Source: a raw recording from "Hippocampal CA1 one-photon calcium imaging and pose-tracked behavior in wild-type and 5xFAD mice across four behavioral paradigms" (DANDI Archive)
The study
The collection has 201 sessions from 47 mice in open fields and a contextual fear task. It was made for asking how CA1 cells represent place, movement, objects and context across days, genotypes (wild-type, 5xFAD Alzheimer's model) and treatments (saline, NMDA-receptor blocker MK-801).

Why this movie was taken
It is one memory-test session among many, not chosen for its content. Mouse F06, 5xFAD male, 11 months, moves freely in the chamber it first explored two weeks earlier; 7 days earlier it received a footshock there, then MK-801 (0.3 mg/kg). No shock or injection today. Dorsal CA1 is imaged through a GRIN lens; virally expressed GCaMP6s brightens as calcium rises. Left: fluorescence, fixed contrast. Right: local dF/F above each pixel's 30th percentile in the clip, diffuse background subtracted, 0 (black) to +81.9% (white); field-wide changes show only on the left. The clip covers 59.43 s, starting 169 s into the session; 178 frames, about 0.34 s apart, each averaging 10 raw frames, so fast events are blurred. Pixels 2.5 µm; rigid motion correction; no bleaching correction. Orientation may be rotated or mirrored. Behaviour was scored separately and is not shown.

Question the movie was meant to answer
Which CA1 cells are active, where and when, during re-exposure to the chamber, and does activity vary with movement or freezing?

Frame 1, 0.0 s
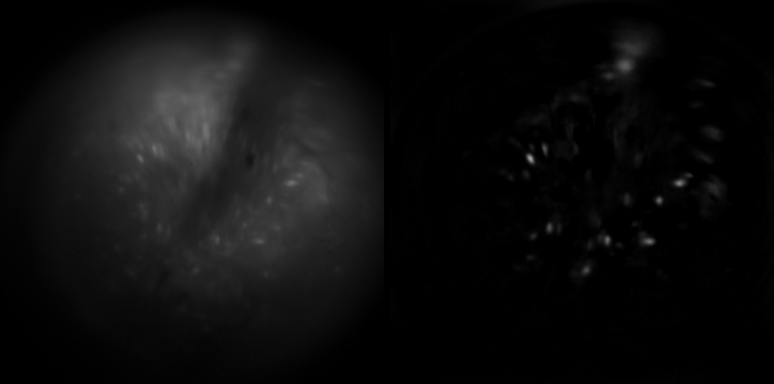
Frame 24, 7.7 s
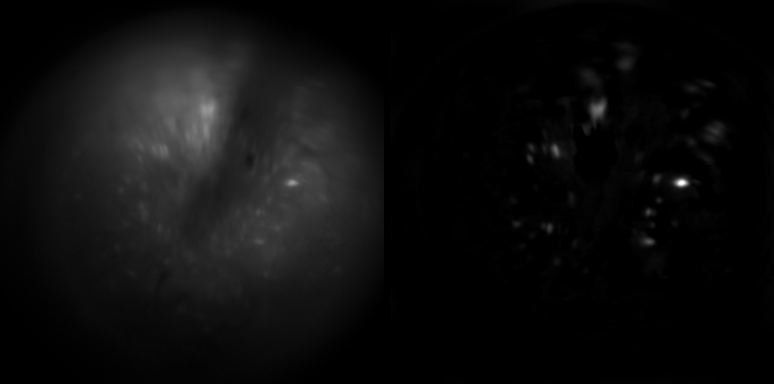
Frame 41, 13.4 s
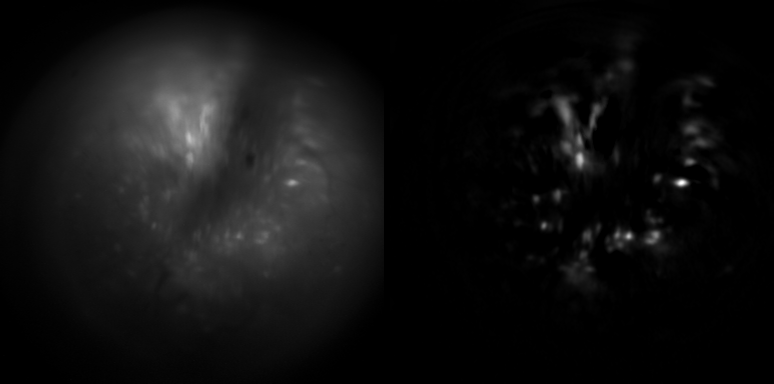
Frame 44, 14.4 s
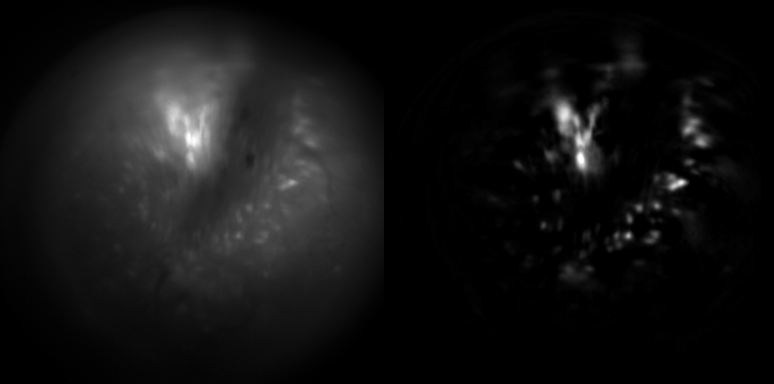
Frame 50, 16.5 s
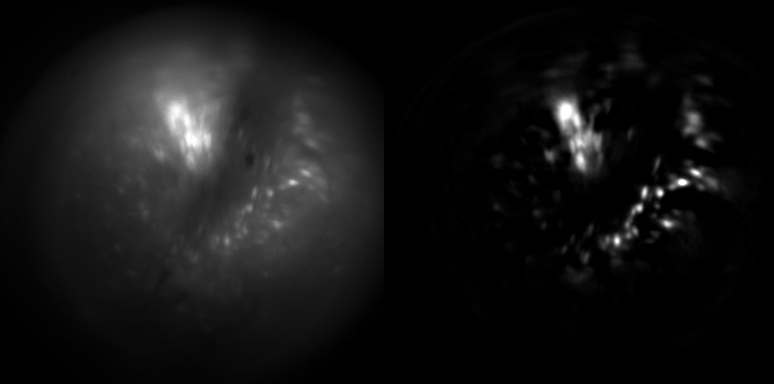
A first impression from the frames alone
The start site was active about 27 s earlier without launching a wave. Seen: a broad patch builds at about 6 s, persists to 11.8 s and fades. It lies at nearly the same place beside the upper vessel as the patch that starts the large event at 33.6 s. The first stays local and moderate; the second grows into the travelling event. Notes also report a bright patch in about this place two weeks earlier. Inference: this may be a hyperexcitable focus that sometimes crosses a threshold, with the first event abortive. It may instead be a densely labelled, well-focused or normally active spot.

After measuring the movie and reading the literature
Earlier local glow beside a later calcium wave
In one mouse, a small patch of hippocampus glowed for about ten seconds, and 27 seconds later the one slow calcium wave in the clip began in neighbouring tissue about 30 micrometres away; with one patch and one wave, this does not show that the patch is the wave's trigger point.

What is missing comes first: one patch and one large wave in one minute of one mouse cannot show a threshold. The needed test, every activation of the site across whole sessions and days, could not be run here.

CA1 of this mouse has a bright strip beside a large vessel. A patch in it begins to glow at frame 19, peaks near 9 s at 0.59 dF/F and is about 38 µm wide on the unclipped raw panel, far above noise and with motion under 1 px. At about 33 s a wave starts nearby. Both are real.

Are they the same place? The footprints overlap (IoU about 0.38), more than random placement in the wave's territory gives (2.0% of draws). That counts against my reading. But the first tissue to brighten differs: (211,108) for the patch, (199,113) for the wave, 32 µm apart. Along the line between them the two onsets have opposite profiles, and the wave's seed crosses threshold one frame earlier. NMF also separates them. Neighbouring cells or clusters are the simplest account (inference).

Was the patch special? In the first 13 s, yes: it was the strongest place in the future wave area. Later it was overtaken by a V-shaped event at 13-28 s that started about 125 µm away, reached 130 µm across and activated the wave's own seed more than the patch had. In the last 4 s before the wave the patch was quiet. Six broad detections within 70 µm of the seed, at four times, preceded the wave; the patch is one of them. The clip therefore gives no ground for choosing it as the abortive start.

The same flank was active two weeks earlier, but alignment is uncertain by tens of micrometres. A broad slow event over 200 µm also appears in a wild-type saline mouse, 1 of 5 other movies, so amyloid or MK-801 need not be invoked for such events; F06's own cause is untested.

The wave's size and later speed, about 207 µm and 12-15 µm/s, resemble the microwaves described after AAV indicator expression (PMC11265795), with similar titre. A focus that makes both local and spreading events is published for drug-induced cortical seizures (PMC5550430).

Averaging ten frames could blur the order of onset and scatter could swell the overlap; neither would readily create the patch. I read it as local activity in a strip that is easily recruited. The abortive-focus reading remains possible, about 15%.

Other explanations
1. Hyperexcitable microdomain, first event subthreshold (about 15%). For: overlap above chance (2.0%), A joins the wave within one frame, patch peak only 20 µm from the wave seed. Against: ignition 32 µm apart, W leads, A quiet for 4 s before, the V event intervened. n=1.
2. The patch was the first step of the V event (about 8%). For: A still raised when V began, and forms the V's right arm. Against: V ignites about 125 µm away with no visible front from A.
3. Ordinary behaviour-linked firing, unrelated to the wave (about 11%; differs from the best explanation in needing no easily recruited strip). The patch starts within a freezing bout (5.6-7.8 s), the wave outside one (metadata); n=1 each, untestable.
4. Artefact (about 1%). Present in the raw panel, unclipped, shifts under or at 1.0 px. Ten-frame averaging could hide the fine firing order, and optical scatter broadens the footprints and may create part of their overlap; neither would readily make a 10 s patch or a 13 px ignition shift. The local-background step affects only the right panel. Excerpting 59 s hides how often the site fires without a wave.

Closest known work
PMC11265795 (opened, passages read), nearest for the wave: Ca2+ microwaves in CA1 after AAV GECI expression, 200-300 µm, 5-25 µm/s, plateau-like, in wild-type and disease-model mice, including an Alzheimer model (3 of 6). Same: CA1, AAV, GCaMP6s, similar titre, about 207 µm, about 12-15 µm/s after a faster first 2 s. Different: synapsin promoter and two-photon there, CAG and one-photon here. The passages I read, including a search for initiation and site words, did not describe repeated ignition sites or abortive starts.
PMC5550430 (opened, passages read), nearest for the idea: local interictal events and spreading seizures share a focus in picrotoxin-treated visual cortex (94 +/- 4% of events start in V1 near the pipette, clustered within 0.32 +/- 0.12 mm). Different: drug-made cortical focus, LFP, many events, larger scale.
PMC12405281 (opened, passages read): 5xFAD CA1 miniscope during fear conditioning; those passages do not describe travelling waves.
PMC4770289 (abstract only): kainic-acid epileptiform calcium in CA1; no convulsant was given here.
Left as new: only the untested idea of stable ignition sites for such waves.

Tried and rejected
Identical start pixel: rejected by growth peaks, NMF and line profiles. Motion as cause of the 13 px offset: shifts 1.0 px or less. Whole-period percentile of the patch (75th-87th) as evidence that it is unremarkable: weakened, because it depends on the V event. Chance explanation of the overlap: not secured, 2.0% for one patch. NMF in a check failed on a parameter and was rerun in a check. Registration to the session two weeks earlier: correlation 0.67, but vessel marks differ by about 16 px, so same-site claims across days are unproven. Genotype or MK-801 as necessary for broad slow events: wild-type saline F32 also shows one (component up to 334 µm across, frames 58-178, which probably joins several events). F32's site (155,83) showed 0.1-0.2 dF/F at about frames 65-81 before reaching 1.2-1.3 at frames 101-105; scatter from its first event could give this, so not counted.

